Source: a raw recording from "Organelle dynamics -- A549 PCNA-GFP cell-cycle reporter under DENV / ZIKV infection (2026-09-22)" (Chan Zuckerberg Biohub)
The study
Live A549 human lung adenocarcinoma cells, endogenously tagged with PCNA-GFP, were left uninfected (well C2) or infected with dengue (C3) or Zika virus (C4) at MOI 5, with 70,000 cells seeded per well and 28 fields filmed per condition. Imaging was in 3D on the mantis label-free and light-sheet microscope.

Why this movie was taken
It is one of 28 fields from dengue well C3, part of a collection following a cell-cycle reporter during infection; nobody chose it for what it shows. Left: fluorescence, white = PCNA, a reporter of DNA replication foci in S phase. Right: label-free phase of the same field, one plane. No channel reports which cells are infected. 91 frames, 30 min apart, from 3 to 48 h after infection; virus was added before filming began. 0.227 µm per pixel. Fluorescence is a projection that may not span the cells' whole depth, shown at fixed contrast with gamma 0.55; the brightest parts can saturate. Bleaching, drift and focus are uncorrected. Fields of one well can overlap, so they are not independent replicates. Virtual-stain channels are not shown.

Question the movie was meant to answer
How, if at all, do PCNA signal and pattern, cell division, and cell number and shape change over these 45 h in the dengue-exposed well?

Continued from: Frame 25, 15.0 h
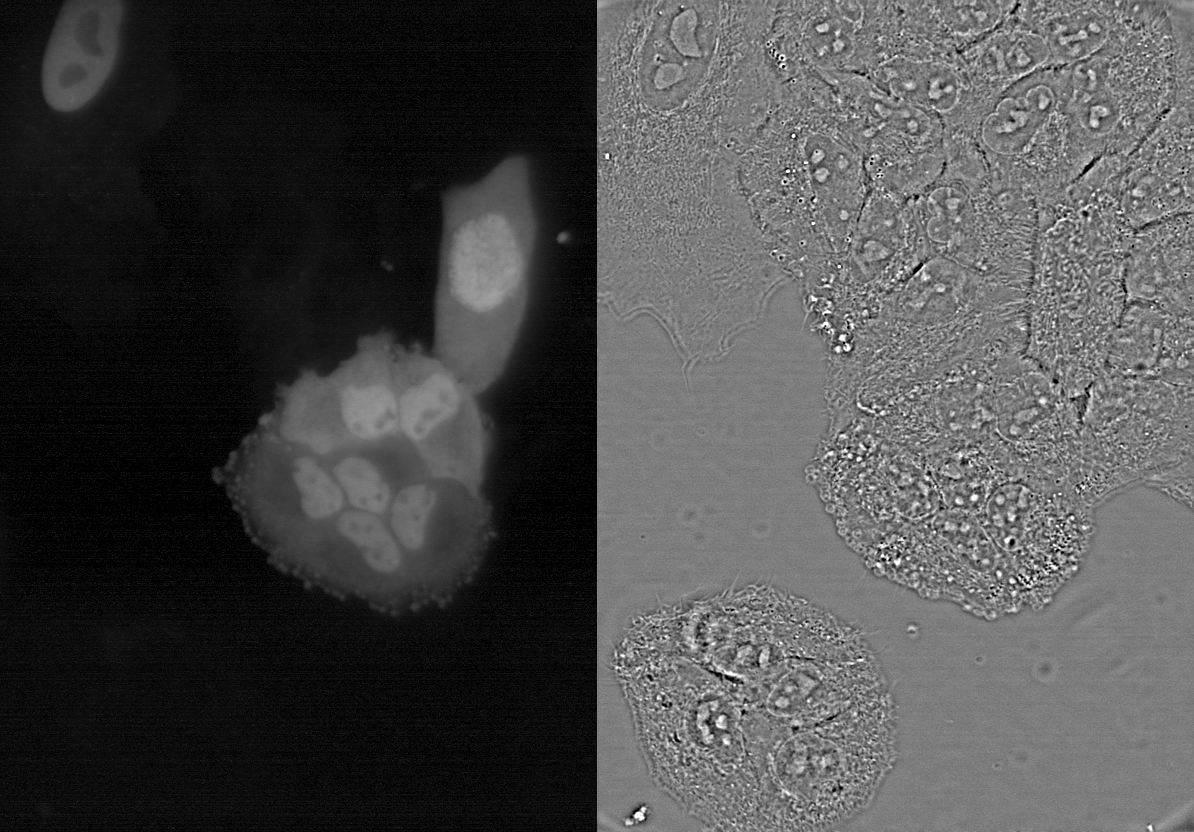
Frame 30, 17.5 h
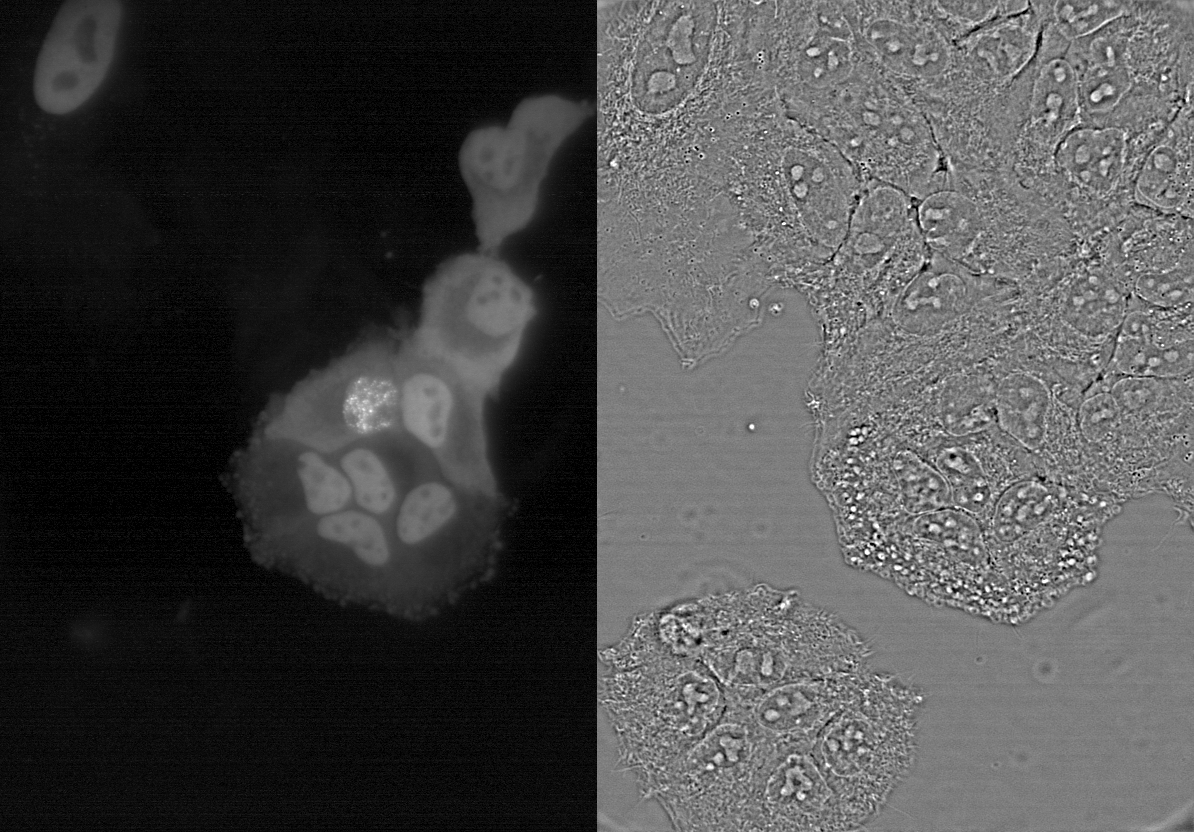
One daughter of the brightest cell crosses from G1 into S between 17.0 and 17.5 h, as its smooth nuclear PCNA resolves into many bright speckles. Clamps are probably being loaded at newly fired origins, about 7 h after the daughters separated. Its sister stays smooth, so the pair has lost step at S entry, probably through variation in CDK2 activation; the four lower daughters also remain in G1.

The 15.0 h mitosis completes quickly: chromosomes exclude PCNA as a metaphase plate at 15.5 h, two daughters appear by 16.0 h, and PCNA is re-entering their nuclei from 16.5 h. Labelled cells now number nine.

In the detached cluster, two neighbours round up together at 16.0 h on dense retraction fibres, with a clear chromosome plate in at least one, flatten by 16.5 h while their nuclei are still indistinct, and become four cells with re-formed nuclei by 17.0 h. The cluster's other two nuclei persist, so it now holds six cells. The granular body that docked on this cluster at 11.0 h is again conspicuous near its free edge; since no member nucleus is missing, it is foreign debris, engulfed or overlying, and not a death here. The upper-edge nucleus remains smooth.

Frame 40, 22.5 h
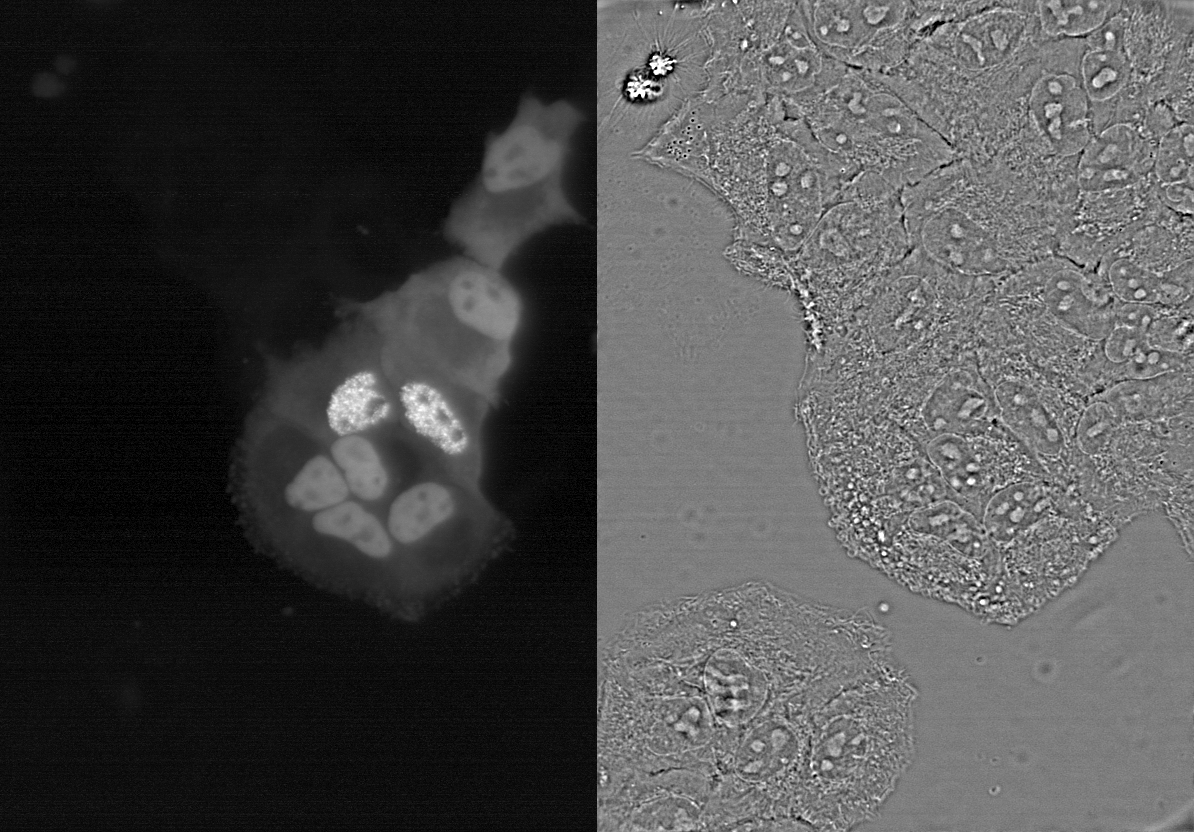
The second daughter of the brightest cell enters S between 19.0 and 20.0 h, as its smooth nuclear PCNA breaks into bright speckles around dark nucleoli. It trails its sister by roughly 2 to 3 h, a modest difference in G1 length. The first daughter's nucleus enlarges and fills with dense fine foci, still an early-to-mid S pattern after at least 5 h. The four lower daughters and the latest pair keep smooth nuclei, probably in G1.

The upper-edge cell dies. Still spread with a smooth nucleus at 20.0 h, it has collapsed into refractile, granular fragments by 21.0 h; by 22.5 h two clumps remain on retraction fibres with only faint PCNA. Such rapid shrinkage and fragmentation suggests apoptosis. It never entered S on film, but dengue cannot be assigned as the cause. Eight labelled cells remain.

In the detached cluster, the earlier granular body now seems to lie within a neighbour's outline, possibly engulfed or merely overlying it.

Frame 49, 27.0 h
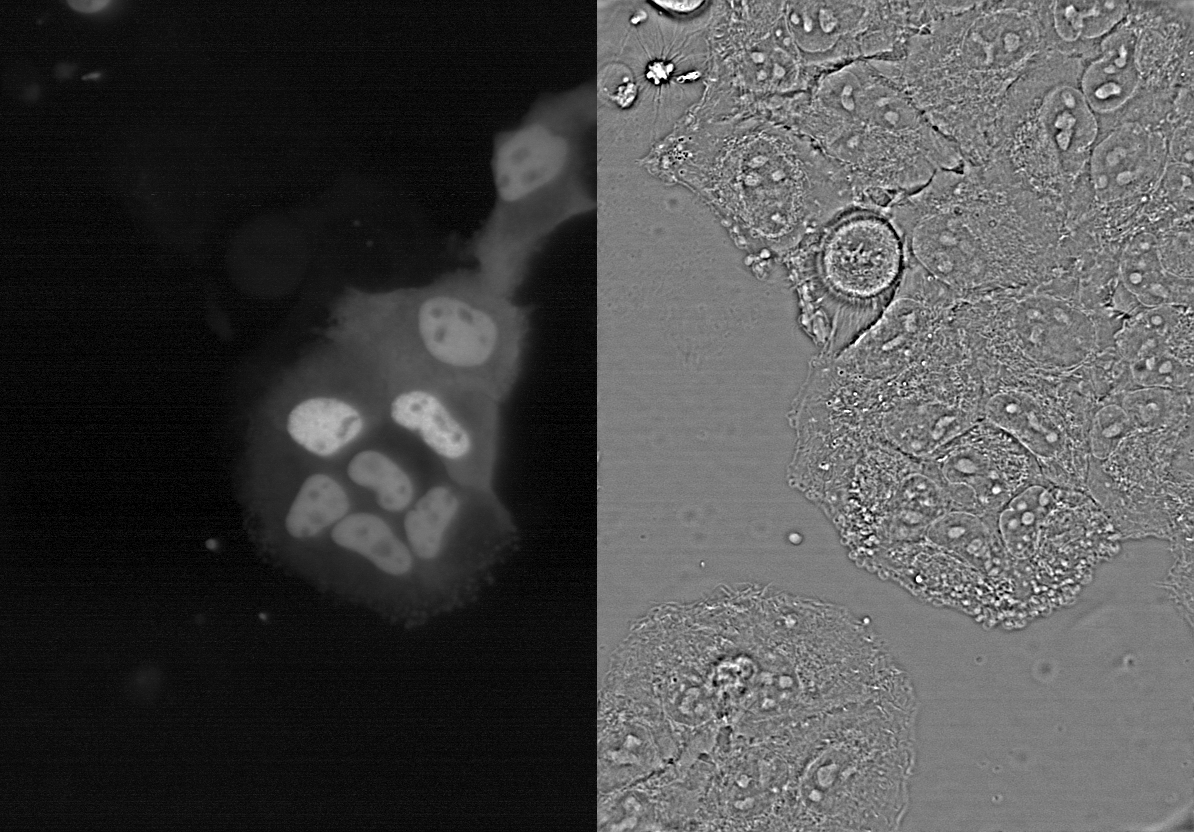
The brightest cell's two daughters abruptly lose their replication foci: densely speckled through 23.0 h, both nuclei drop to roughly half the focus contrast by 23.5-24.0 h and stay only finely granular through 27.0 h, still brighter than neighbours. Nucleoli and neighbouring cells stay as sharp as before, so a focal shift is unlikely. They skip the coarse late-S clumps their mother showed. The first had been in S for about 6 h and the second for only about 4 h, whereas daughters in an uninfected field of this experiment keep strong foci for some 13 h. Because both change together despite entering S 2 to 3 h apart, a shared stress that stops replication and unloads clamps is more likely than normal completion, though its source is unseen.

The other six labelled nuclei stay smooth. The four lower daughters, now about 15 h past division, have remained in apparent G1 roughly twice as long as the first daughter to enter S; crowding, differing growth or infection could contribute.

Unlabelled cells keep dividing. A detached-cluster cell pulls in its margin on retraction fibres at 24.0 h with condensed chromosomes in place of its nucleus, and two neighbouring nuclei replace the former one by 25.0-25.5 h, the granular body lying over one of them. A very weakly labelled cell at the island's free edge rounds up between 26.0 and 27.0 h, probably entering mitosis.

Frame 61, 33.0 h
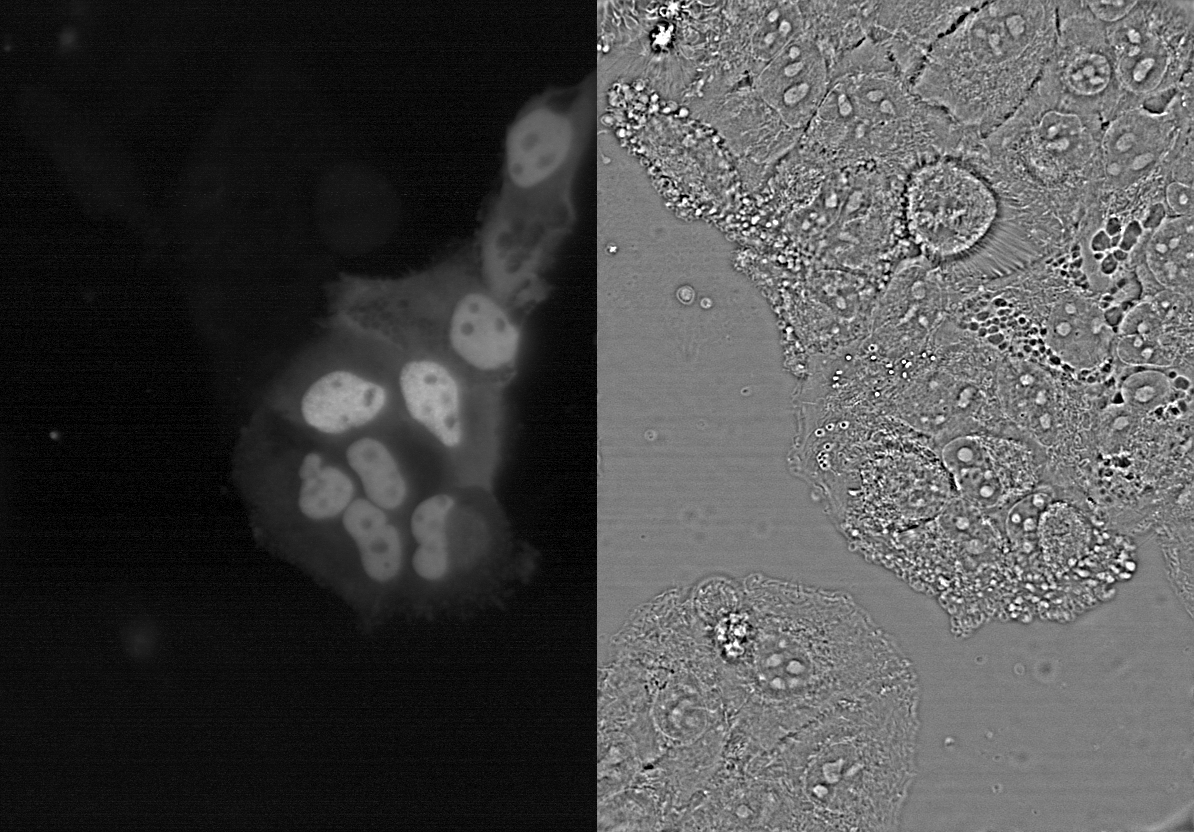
The cells now show cytoplasmic stress alongside continued division of unlabelled neighbours. Two lower daughters develop rounded, granular masses beside their nuclei: the rightmost nucleus is pressed into a kidney shape from 28.0-29.0 h, and the leftmost becomes lobed. In other cells, flavivirus replication compartments converge beside the nucleus (PMC10754076), where they might press on it, but an overlapping neighbour or swollen organelles could do the same, and uninfected cells of this experiment can also have curved nuclei.

Large vacuoles appear in several cells toward the island's interior around 32.0-33.0 h. Holes in the cytoplasmic PCNA of both daughters of the 15.0 h mitosis suggest that they displace cytosol. Membrane-traffic or ER stress may be responsible, but uninfected cells here also build up clustered vacuoles, so they are no sign of infection by themselves.

The two brightest nuclei stay finely granular and enlarge by about a quarter, to roughly 155 µm², without late-S clumps or mitosis, favouring stalled replication with continued growth. The other six stay smooth; the four lower daughters are about 21 h past division. The cell rounded at 27.0 h has split into two by 27.5 h. Its edge neighbour rounds at 28.5 h and respreads by 29.0 h, a cell farther into the island rounds at 31.5 h, and another does at 33.0 h, so mitotic entry continues. Eight labelled cells persist.

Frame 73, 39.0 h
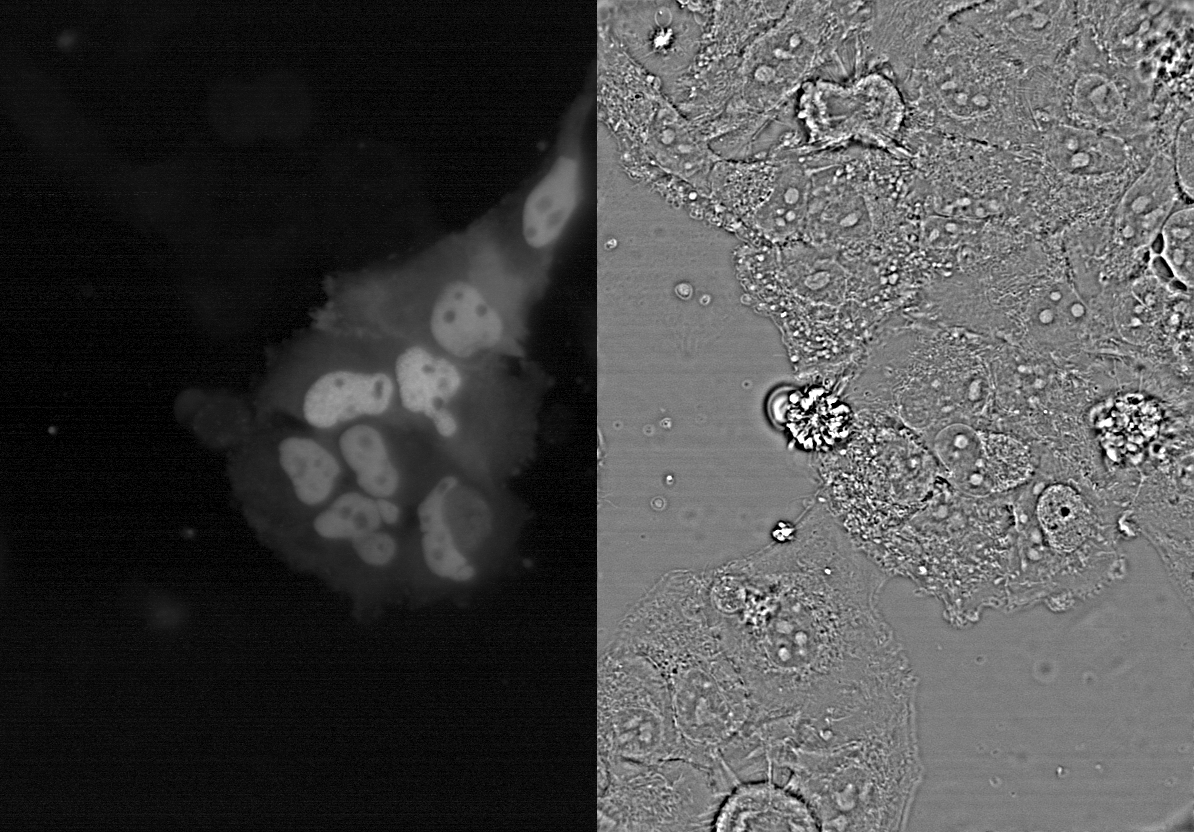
Cell damage now runs alongside continued division. Dense, granular bodies appear between 37.0 and 38.0 h, one at the island's free edge and others farther in. The edge body has a pale bleb and faint PCNA, fitting apoptotic remnants; appearing at several sites within half an hour, they may be floating corpses that settled here. The vacuoles shrink over the same period, and the holes in the cytoplasmic PCNA of both daughters of the 15.0 h mitosis close by 39.0 h, so those cells survive a reversible swelling of their membrane compartments.

All eight labelled cells persist without mitosis. One of the two brightest nuclei pinches out a lobe from about 36.0 h, and a lower daughter's becomes multilobed by 39.0 h, suggesting cytoskeletal or organelle pressure. The rightmost nucleus curves around a sharply bounded, weakly PCNA-positive body, making an engulfed cell more plausible than I allowed. The brightest pair remains granular; the lower four are about 27 h past division.

The cell rounded at 33.0 h reflattens by 34.0 h. A cell near the top rounds at 36.5 h and flattens within half an hour, as dividing cells do here, and another near the top is cleaving at 39.0 h, its faint PCNA in two lobes. A detached-cluster cell also rounds. Infection status remains unknown.

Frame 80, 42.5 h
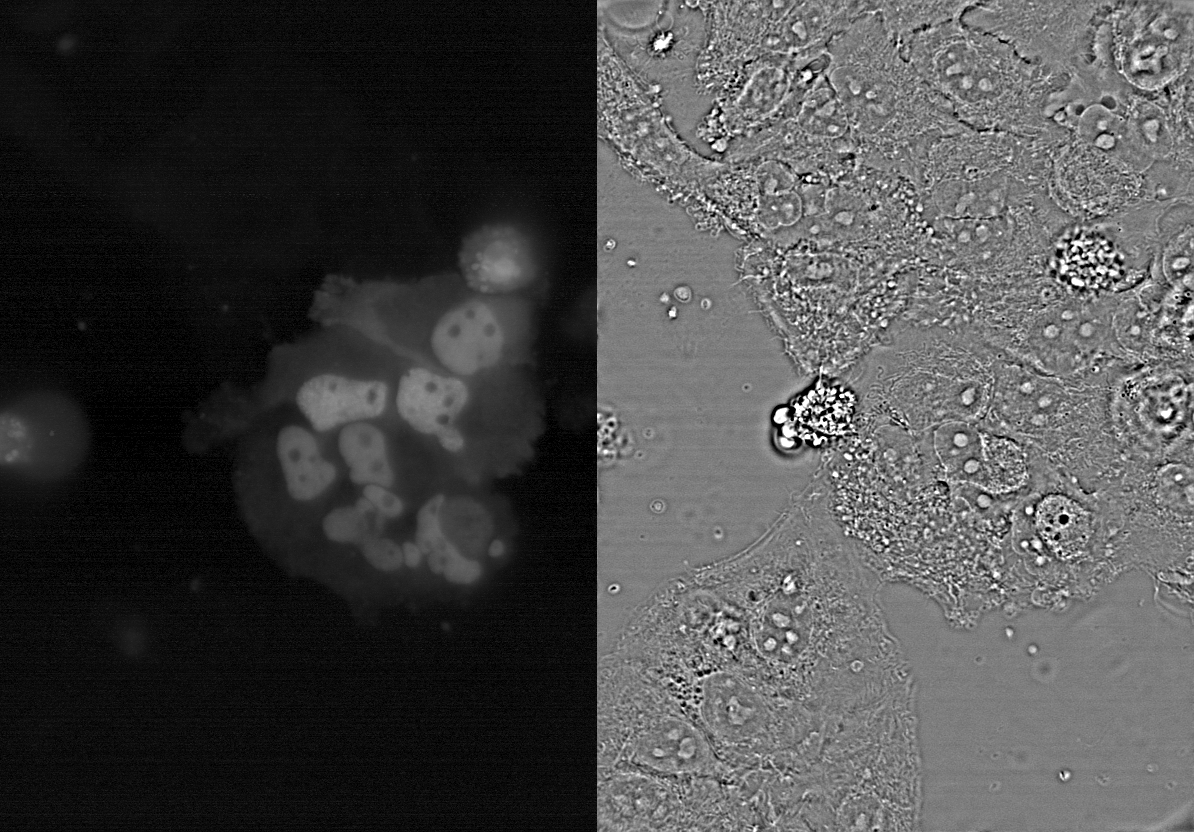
One labelled cell dies, probably a daughter of the 15.0 h mitosis. Its nucleus is smooth with clear nucleoli as it draws in its long process and moves beside its sister by 41.0 h. The cell pulls in its margins at 41.5 h, and by 42.5 h it is a dense granular ball with irregular PCNA leaking from a shrunken nucleus. That sequence fits apoptosis rather than mitosis; the trigger is unknown. Seven original labelled cells remain. A blurred, PCNA-positive body arriving at the island's free side from 41.0 h is probably a floating corpse.

Two lower daughters' nuclei break into separate-looking lobes while their cells stay spread. The pieces retain PCNA, so their envelopes are probably intact; mechanical deformation is more likely than mitosis, though thin bridges may be hidden. The leftmost daughter's nucleus, lobed at 33 h, has instead returned to a nearly plain oval, so such distortion can reverse. The brightest pair stays granular, and the lower four are about 30 h past division.

The cleaving cell completes division and reflattens by 39.5 h. In the detached cluster, the rounded cell also flattens by 39.5 h, just as a neighbour rounds up on retraction fibres and flattens by 40.0 h, so mitotic entry probably continues there, although the field edge hides most of both.

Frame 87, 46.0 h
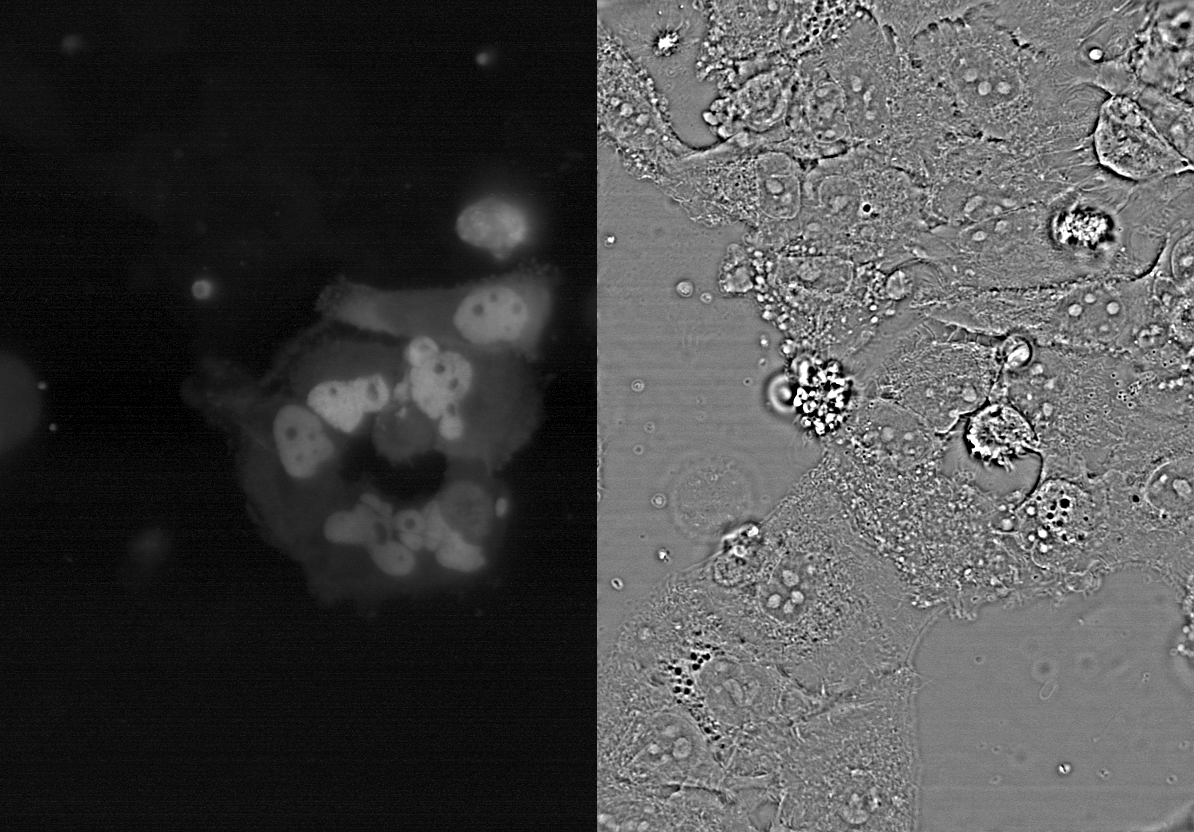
A second labelled cell dies, probably one of the four lower daughters. Its nucleus is smooth and normal in size through 45.0 h, then shrinks and brightens at 45.5 h as the cell pulls in, opening a gap among its neighbours. By 46.0 h it is a granular ball on retraction fibres with only weak PCNA, and a small PCNA-rich fragment lies along a strand from it. Nuclear shrinkage before loss of signal and fragmentation fit apoptosis better than mitotic rounding; PCNA may leak out as membranes fail. Infection, lost adhesion or prolonged non-cycling could contribute. Six original labelled cells remain.

The 42.5 h corpse stays compact without dividing, supporting that death. The body denting the rightmost nucleus gains vacuoles, consistent with digestion of an engulfed corpse.

The bright pair stays granular, and the three surviving lower daughters, about 33 h past division, remain without foci. An unlabelled cell near the top contracts at 46.0 h, either for mitosis or by detaching.

